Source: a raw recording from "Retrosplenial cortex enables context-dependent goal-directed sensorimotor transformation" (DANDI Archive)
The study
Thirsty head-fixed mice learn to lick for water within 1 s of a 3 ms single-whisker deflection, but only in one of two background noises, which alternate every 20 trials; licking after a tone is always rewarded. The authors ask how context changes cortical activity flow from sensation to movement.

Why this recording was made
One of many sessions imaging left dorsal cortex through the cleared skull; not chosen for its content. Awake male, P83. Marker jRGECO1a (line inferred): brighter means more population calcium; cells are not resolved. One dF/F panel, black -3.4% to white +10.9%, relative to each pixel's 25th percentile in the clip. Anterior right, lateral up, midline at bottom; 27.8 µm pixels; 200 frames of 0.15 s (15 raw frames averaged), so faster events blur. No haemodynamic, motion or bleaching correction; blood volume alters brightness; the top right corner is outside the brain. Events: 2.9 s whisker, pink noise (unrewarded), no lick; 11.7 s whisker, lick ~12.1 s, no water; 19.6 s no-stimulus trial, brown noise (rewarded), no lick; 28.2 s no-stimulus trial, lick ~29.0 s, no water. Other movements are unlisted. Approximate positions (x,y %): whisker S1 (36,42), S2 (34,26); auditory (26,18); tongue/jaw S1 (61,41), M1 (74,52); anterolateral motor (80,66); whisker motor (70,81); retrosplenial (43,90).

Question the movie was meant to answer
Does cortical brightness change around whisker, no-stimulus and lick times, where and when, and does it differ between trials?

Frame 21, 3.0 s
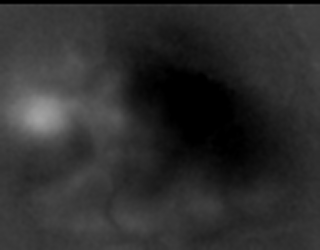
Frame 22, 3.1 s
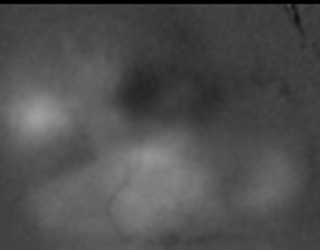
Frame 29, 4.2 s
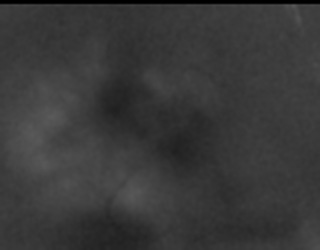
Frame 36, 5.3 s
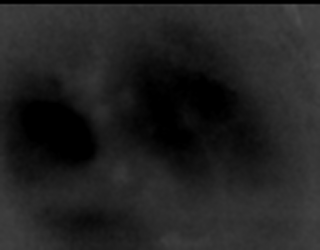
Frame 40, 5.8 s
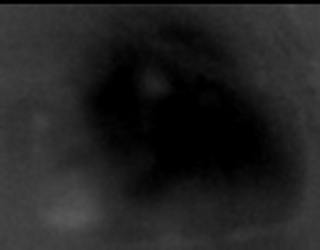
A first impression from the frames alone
Both touches are followed by body-map activation and signs of displacement, even when the mouse does not lick. Seen: trunk/limb cortex rises abruptly at 3.1 s and 11.8-12.0 s. In the same steps the frontal-lateral streaks change and the midline spot turns dark. Neither no-stimulus time shows this. Inference: the deflection, or a coil sound or vibration, may evoke a postural twitch or startle in both trials. The trial without a lick would then still contain a motor response, only not an orofacial one. That matters for the study, because medial and frontal 'sensory-to-motor' flow could partly be body reafference. Only two touches are available and arousal remains possible.

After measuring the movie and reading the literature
Some ignored whisker taps may trigger body movement
In head-fixed mice, 2 of 4 whisker taps that calcium-imaged mice did not lick for were followed within half a second by both strong activity in trunk and hindlimb cortex and a small shift at the image edge, which hints, without body video to prove it, that a trial without a lick is not always a trial without movement.

The tests that would settle this could not be run: there is no body video, no raw frames to register and no coil-only trial. Body movement is inferred, and its trigger is untested.

Trials in which a mouse withholds its lick are usually read as trials without a motor response. The first reader doubted this from two touches. Both are followed by a steep rise in trunk/hindlimb cortex: from the display floor to +6.3% after the unlicked one, and from +0.2% to the display ceiling after the licked one. Part of the first rise is recovery from a dark state. Tissue outside the brain shifts in the same 0.15 s bins; the two shift patterns match at r = 0.96, do not follow local brightness, and leave an opposite-sign offset. The midline spot, the other motion clue, is not one: it always shows about a third of its surround's change.

Counted across the movies, the paired response is intermittent. In calcium mice, 2 of 4 unlicked touches show both signs, one shows mainly a trunk rise, and one, in the same mouse's other session, shows neither. In calcium-insensitive mice, 1 of 4 unlicked touches has a corner step, or 2 of 4 if the lateral edge counts. None of six no-stimulus times has a clear corner step within 0.45 s, though one has it 0.6 s later. The statistics are weak. The edge test ranges from p = 0.006 to 0.137 for calcium mice depending on box and window. The trunk rise beats random times after touches (p = 0.004), but trunk contrast does so equally after no-stimulus times (0.021 and 0.024), so touch-specificity is not shown. Trunk and edge steps also occur away from trials.

The best reading is an occasional body movement after the coil event, with trunk cortex reporting or driving it (about 55% for the unlicked touch). Arousal or spread of the whisker response into medial parietal cortex is the main rival; a preprint places such spread before overt movement. Touch, coil sound and vibration cannot be separated, since the coil lies under the head.

The source paper tracks jaw, whisker and pupil with face cameras and argues from the first 200 ms that these do not explain its context effect. I found no body tracking in the passages read. The shift here starts about 0.15-0.25 s after touch, so it bears mainly on later activity and does not challenge the earliest retrosplenial result. Body movement evoked by sound, and body movement in widefield whisker tasks, are known. What is left is a possible new case of a known kind.

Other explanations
1. Stimulus-driven spread or arousal as main cause of the touch 1 trunk signal (about 25%). For: a dark lateral state ends abruptly after touch [1, 7]; PB189 23.1 s has trunk rise with only 1.0-1.5x corner change [17, 37]; a preprint finds medial parietal activity stimulus-aligned and before overt movement [36]. Against: the edge shift still needs a mechanical cause.
2. Spontaneous movement by coincidence (about 15%). For: in the main clip off events, 4 trunk steps came without a corner step and 2 with (other5 10 and 4; other3 7 and 12; other2 0 and 7) [17]; PB176 moves about 0.6 s after a no-stimulus onset [14]. Against: both main touches rank 2-3 of 200 within two bins; 0 of 6 no-stimulus times do so within 0.45 s in the corner boxes [37].
3. Motion artefact making the trunk signal itself (about 5%). Against: the corner pattern returns in two frames (12.2, 7.7, 0.2) while trunk activity lasts about 1 s [22, 17]; in tdTomato the largest change is elsewhere (x 14, y 92%) [22]. A caution: tdTomato trunk ROI does rise 2.5 points after PB197's touch [17].
4. Coil sound or vibration, or direct mechanical jolt, as trigger: not separable; the coil lies under the head [33]. A 3 ms jolt alone fits poorly with a shift held for about 0.3 s in touch 1 and with tone-lick trials sharing the pattern.
5. Haemodynamics: too fast at onset; may shape later vessels and sinus.

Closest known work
Nearest in preparation: PMC7142160 (Gilad & Helmchen 2020, passages opened [30]): widefield whisker task with body video; body movement rises with learning and widespread activity mixes with touch responses. Differs: texture touch, not a 3 ms deflection, and not unlicked twitches.
Nearest in idea: PMC9905016 (Bimbard 2023, passages opened [23]): sounds evoke small body movements, some startle-like <50 ms, accounting for visual-cortex activity. Differs: sound, probes, measured video.
PMC13326863 (Zimmer-Harwood 2026, passages opened [24]): sound-triggered and spontaneous whisking with whole-body twitches.
PMC8285666 (Esmaeili 2021, passages opened [35]): whisker deflection, widefield; limb/trunk and PPC delay activity, selective to hits; localises to ALM without jaw movement.
PMC13733777 (2026 preprint, passages opened [36]): medial parietal propagation before overt movement; a counter-example to reafference.
PMC13313688 (source, opened).
Left as new: only the possible case of brief single-whisker (or coil) events in unlicked trials with trunk/hindlimb activation plus an edge shift, in 2 of 4 such touches.

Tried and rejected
Midline spot as motion marker: rejected, fixed fraction of its surround [14]. Streak as stray light: brightness r 0.13 and sign reversal [22]. Trunk signal as motion artefact: different time course [22]. Pooled edge test: box- and window-dependent, so not relied on [17, 37]. Trunk rise specific to touch: not shown, since no-stimulus times give a similar contrast result (p 0.024 vs 0.021) [17]. PB195 (tdTomato) 2.9 s was first counted as nothing; a wider look shows a lateral-edge step at frame 22 (3.6 to -0.95 over frames 20-22, rank 3), so the count is now given both ways [37]. No-stimulus absence: true in the main clip, but PB176's no-stimulus trial has a trunk rise to 6.4% and corner step 4.5x about 0.6 s later [14].
Could processing have made it? Averaging 15 raw frames cannot create the shift but hides order within 0.15 s. dF/F division magnifies edge changes where raw light is low, so the shift's size in pixels is unknown. Display floor and ceiling clip the trunk trace. The short excerpt limits counts; it was not chosen for content.
Searches for whisker-evoked whole-body twitch with widefield imaging gave no direct match [20, 25-28, 31, 32]; weak evidence of absence.

